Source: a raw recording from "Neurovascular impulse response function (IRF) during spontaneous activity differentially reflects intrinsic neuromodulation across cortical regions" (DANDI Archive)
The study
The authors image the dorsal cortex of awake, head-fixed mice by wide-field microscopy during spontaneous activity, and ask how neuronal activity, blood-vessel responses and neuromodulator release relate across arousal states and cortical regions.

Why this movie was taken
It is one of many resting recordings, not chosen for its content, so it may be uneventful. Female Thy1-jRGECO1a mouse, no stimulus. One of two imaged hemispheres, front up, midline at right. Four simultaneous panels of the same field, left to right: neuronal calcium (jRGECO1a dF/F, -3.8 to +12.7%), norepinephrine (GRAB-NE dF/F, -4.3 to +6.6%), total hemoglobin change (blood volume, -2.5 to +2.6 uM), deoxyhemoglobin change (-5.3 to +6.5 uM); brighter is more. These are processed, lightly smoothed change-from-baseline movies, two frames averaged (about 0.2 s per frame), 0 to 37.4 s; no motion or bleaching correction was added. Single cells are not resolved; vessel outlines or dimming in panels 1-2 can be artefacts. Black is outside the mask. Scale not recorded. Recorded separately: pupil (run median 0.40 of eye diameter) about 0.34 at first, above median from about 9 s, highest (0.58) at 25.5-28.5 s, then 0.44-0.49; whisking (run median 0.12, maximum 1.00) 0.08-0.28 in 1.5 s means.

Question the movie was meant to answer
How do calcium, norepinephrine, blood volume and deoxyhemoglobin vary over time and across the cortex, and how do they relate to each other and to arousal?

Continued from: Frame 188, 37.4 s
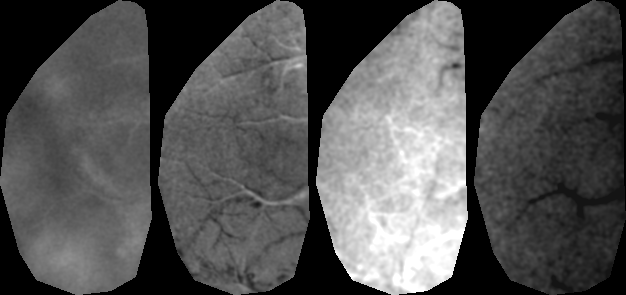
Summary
Active cortical neurons recruit arteriolar dilation, bringing in oxygenated blood that clears deoxyhemoglobin first from tissue and then from draining veins. Arousal-linked norepinephrine may alter neuronal excitability and vessel tone on top of this. At first the mouse had a small pupil, and a travelling calcium burst (1-2 s) was followed about a second later by more blood and less deoxyhemoglobin everywhere. From 7-8 s, as the pupil widened, calcium rose across the hemisphere, GRAB-NE rose and stayed mostly high, and an arc bordering medial-central cortex fired repeatedly. A strong burst at 16.2-16.8 s filled arteries locally by 18.0 s; half of that filling was lost within about a second, and the rest lasted until firing ended. As firing ebbed and whisking lulled, the cortex deoxygenated (24.0 s), and a posterior and medial-central burst was followed by a flood of blood (25.2 s). Medial-central firing then sustained local hyperaemia until 28.6 s while other regions lost blood. Deoxygenation returned by 30.8 s, with calcium at its lowest, and reversed by about 32 s. GRAB-NE fell from its high, and a burst near 36 s ended in strong posterior and medial-central hyperaemia.

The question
Partly. Calcium is the most regional signal, but its hemisphere average also rises with arousal (about 0% at 0-5 s, 4-8% at 16-20 and 25-28 s, -2% at 31 s). Blood volume follows it locally within about a second when bursts are strong (16-18, 24-25, 27-29.8 and 36-37.4 s). It also swings across the hemisphere with little local match (1.4-2.2, 8-10, 31-32 s). Deoxyhemoglobin is more uniform, usually falls as blood enters, lags in veins, and is highest when calcium and whisking are low. Fast GRAB-NE changes mirror blood volume almost without delay (about -1.4% per uM), as hemoglobin absorption would produce; a constrictor action should instead lead. Allowing for blood volume, a slower rise and fall remains that follows the pupil: low before 7 s, highest at 16-21 and 26-28 s, near baseline after 32 s. A brief hemisphere-wide jump at 36.0 s also precedes any blood change. In other awake mice, noradrenergic axon activity tracks the pupil (PMC5105162). This is one arousal episode, so it cannot establish constriction by norepinephrine or regional rules.

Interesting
1. Neurons along one border of medial-central cortex fire repeatedly (7.0, 11.8, 15-20, 37.2 s) and later enter deep troughs (22.8, 29.0 s). This could mark a functional boundary with strong recurrent drive followed by inhibition. The recurrence is clear, but the mechanism is a guess. Atlas registration, electrophysiology and silencing the thalamic input would test it.

2. Deoxyhemoglobin surges across the hemisphere near 24.0 and 30.8 s as calcium falls and whisking lulls, and each surge ends in rapid refilling. A second recording from this mouse shows surges near 15 and 31 s as calcium and pupil fall. Loss of neuronal drive to vessels at the end of an arousal bout could cause this; so could slower breathing, since breathing alone changes cortical oxygenation in awake mice (PMC6893036). I am confident of the pattern, but not of its cause. Flow, respiration and heart-rate recordings, with local adrenergic blockade, would separate these.

3. Arterial filling after the 16 s burst overshoots, loses about half by 19.0-19.2 s, and then holds about 1 uM above its starting level until firing ends at 20.6 s. Vessels may respond most to burst onset, or norepinephrine may shorten the first dilation, while firing sustains a smaller one, as at 27-28.6 s. I am moderately sure of the two phases from this one burst. Prolonged optogenetic stimulation at controlled arousal levels would test it.

